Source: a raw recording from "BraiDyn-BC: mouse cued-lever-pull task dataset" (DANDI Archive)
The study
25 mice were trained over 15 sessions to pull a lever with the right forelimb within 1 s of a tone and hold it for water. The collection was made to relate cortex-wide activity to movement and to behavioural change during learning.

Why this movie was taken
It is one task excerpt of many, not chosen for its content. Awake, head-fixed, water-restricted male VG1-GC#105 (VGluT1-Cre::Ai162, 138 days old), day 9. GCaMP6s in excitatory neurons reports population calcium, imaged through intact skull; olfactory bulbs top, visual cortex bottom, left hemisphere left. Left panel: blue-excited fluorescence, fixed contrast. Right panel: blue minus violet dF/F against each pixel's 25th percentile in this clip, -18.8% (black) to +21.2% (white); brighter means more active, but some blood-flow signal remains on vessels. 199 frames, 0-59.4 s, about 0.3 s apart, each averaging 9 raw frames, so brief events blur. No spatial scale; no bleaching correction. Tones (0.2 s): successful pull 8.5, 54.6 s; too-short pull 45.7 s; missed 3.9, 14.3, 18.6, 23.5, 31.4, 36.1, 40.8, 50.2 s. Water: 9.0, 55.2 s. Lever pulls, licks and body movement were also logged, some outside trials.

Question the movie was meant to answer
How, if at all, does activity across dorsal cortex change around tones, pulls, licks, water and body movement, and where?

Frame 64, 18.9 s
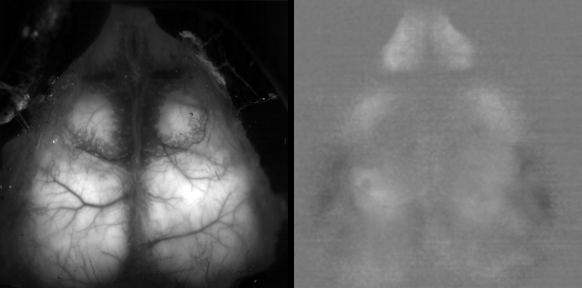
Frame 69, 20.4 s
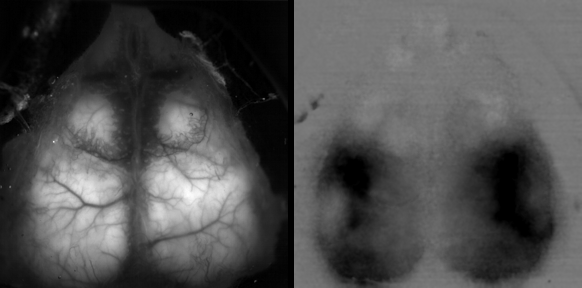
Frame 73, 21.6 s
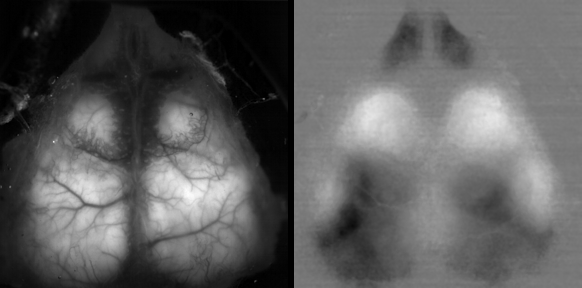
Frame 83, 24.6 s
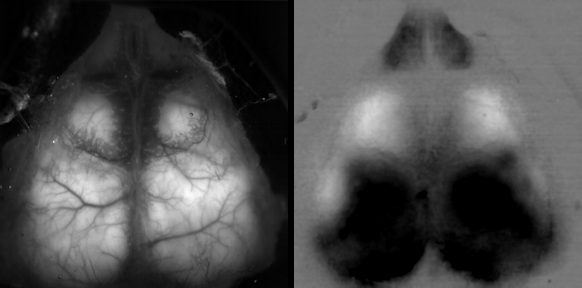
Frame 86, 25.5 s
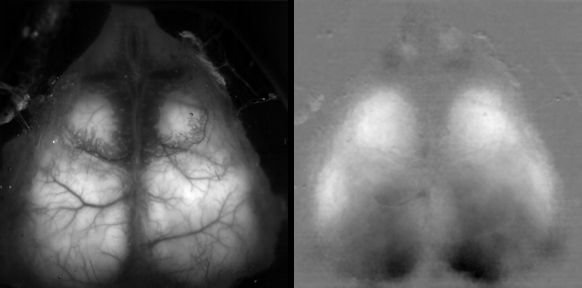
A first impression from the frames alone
Frontal motor cortex goes quiet while posterior cortex reaches its maximum during the most vigorous movement. Seen: at 21.6, 23.7, 24.6 and 25.2 s both frontal areas are at a high corrected value while posterior cortex is at or near the low limit, with a sharp border between them. The same opposition is weaker at 9.9, 33.9 and 48.6 s. Established: vigorous movement commonly recruits frontal cortex as well. Inference: this could be active frontal suppression, a postural movement not driven by frontal cortex, or regional blood flow. With either polarity the two territories move in opposite directions, so a sign error alone cannot remove the opposition.

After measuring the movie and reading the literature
Movement lights posterior cortex; frontal silence unproven
The blue and violet channels of this recording appear to be swapped, so the picture is inverted: limb-sensing and visual cortex was most active during the strongest movement, while the frontal cortex of this mouse did not join in, and most of its apparent silence comes from the blood-flow reference channel.

First, what failed: frontal silence during the strongest movement is not established. Frontal blue fluorescence fell only 2.0% while its violet reference rose 6.9%; a regression correction like the authors' leaves -0.1, the result changes with the baseline, and it does not follow body movement beyond chance in this clip.

The picture itself is real. At 23.7-25.2 s frontal cortex is displayed at the 66th-83rd percentile of its clip values and limb and visual cortex at the 0th-9th. It is episodic: at 20.1-20.4 s frontal is neutral or low, and over the minute the two are uncorrelated. Image shift is at most 0.04 pixel.

The sign is wrong. In the other five files the left panel's fast changes match the right panel's (slope 0.92-1.11); here the slope is 0.00-0.07. The 'blue' image is also about seven times dimmer than in the same mouse's other clips and shows slightly darker vessels. I infer that blue and violet are swapped in this file, either in the deposit or when the movie was made; raw labels were not inspected. The swap, with subtraction and a within-clip baseline, produced the inverted polarity and enlarged the frontal half. It cannot produce the posterior half, where blue rises 14.3% while violet falls 7.3%. Averaging nine raw frames hides onset order.

Undone, the posterior part is ordinary: limb cortex rises in 20 of 20 movement bouts, in 6 clips from 4 mice, and in this clip tracks body movement (r 0.80-0.88). The weakest case is the rest clip, where limb blue alone is not above chance (r 0.24).

The frontal part differs between mice. In blue-minus-violet it falls in 7 of 8 bouts of this mouse and 6 of 8 in blue alone, but rises in its strongest day-13 bout. It falls weakly in 2 of 3 bouts of GC99 and in none of 9 in GC52 and GC66, where frontal cortex rises with the rest, the refuting pattern the first reader named. A modest frontal decrease in this mouse therefore remains possible: the violet rise could follow reduced activity, and brief drops follow two pulls. Cause is untested; one minute per session, 2 s movement bins and no spiking cannot settle it.

Nearest in print is PMC10120783, where S1 dominates steady walking and anterior M2 differs; related are PMC11136495, PMC5883328, PMC9671502 and PMC8285666. None of the passages read describes net frontal silence during gross movement. The practical result is that this file's channels should be checked before use.

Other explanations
1. Real, modest frontal decrease with movement in this mouse (about 30%). For: 6 of 8 bouts in blue, 7 of 8 in B-V; drops of 8-10% right after the pulls/licks at 9 and 46 s with almost no violet change (-1.3 and -6.9 when averaged over whole 2 s bins). The violet rise could itself follow lower frontal activity: violet trails blue negatively by 0.6-1.2 s in 11 of 12 ROIs. Against: -2.0 or less in the main bout, strongest day-13 bout positive, 0 of 9 bouts in GC52 and GC66.
2. Display taken at face value, frontal active and posterior suppressed (about 2%). Against: swap tests and posterior brightening in the same mouse's correctly behaving clip.
3. Wholly haemodynamic posterior signal (below 5%). Against: blue rises while violet falls in the main bout.
4. Brain motion (below 2%): shift at most 0.04 px after the authors' correction; focus change not measured.
5. Saturation, splicing, bleaching (about 1%); the changes reverse.
6. Frontal cortex was raised while still at 13-18 s and returns to its usual level: overlaps with the best explanation; supported by the shrinkage with later or clip-wide baselines.

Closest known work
All opened, passages only. Nearest: PMC10120783, wide-field calcium imaging of locomotion; S1 is most active in steady walk and anterior M2 behaves differently (rises around spontaneous stopping). Same: S1 dominates, M2 differs. Differs: no frontal fall at peak movement in passages read.
PMC12307678: source; arousal-like visual/retrosplenial activity, fast MOs return.
PMC11136495: two-photon; movement ON and OFF neurons intermixed, area means mostly positive, MOs and limb S1 rich in walk-related cells. Differs: no net frontal decrease described.
PMC9671502: motor-cortex inhibition seconds before self-initiated lever pulls. Differs: before the pull.
PMC8285666: cue-driven suppression of tongue/jaw cortex, confirmed by spiking. Differs: brief, learned.
PMC5883328: voltage imaging; running depolarises Mlimb and auditory cortex, hyperpolarises barrel cortex. Differs: areas and signs.
Left as new: only the possible frontal fall in this one mouse, unproven.

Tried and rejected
Face-value reading. Clip-wide frontal-posterior anticorrelation. Frontal-body correlation in the main clip (not above circular shift). Violet weight 0 to 1: posterior stable except rest-clip limb blue (r 0.24, P 0.16 at weight 0); frontal on day 13 depends on it (r 0.01 to -0.44). Hand-picked event windows in a check made GC99 look stronger (B-V about -5) than rule-based bouts do (-0.4 to -2.0, one +0.1); the latter are used. One of my hand-picked rest windows (49-51 s) had no movement and is disregarded. Vessel contrast difference is modest (0.106 vs 0.092). The 'Lmean' column in a check repeats one ROI and is not used. Searches on haemodynamic correction and frontal vascular decoupling gave no direct match.

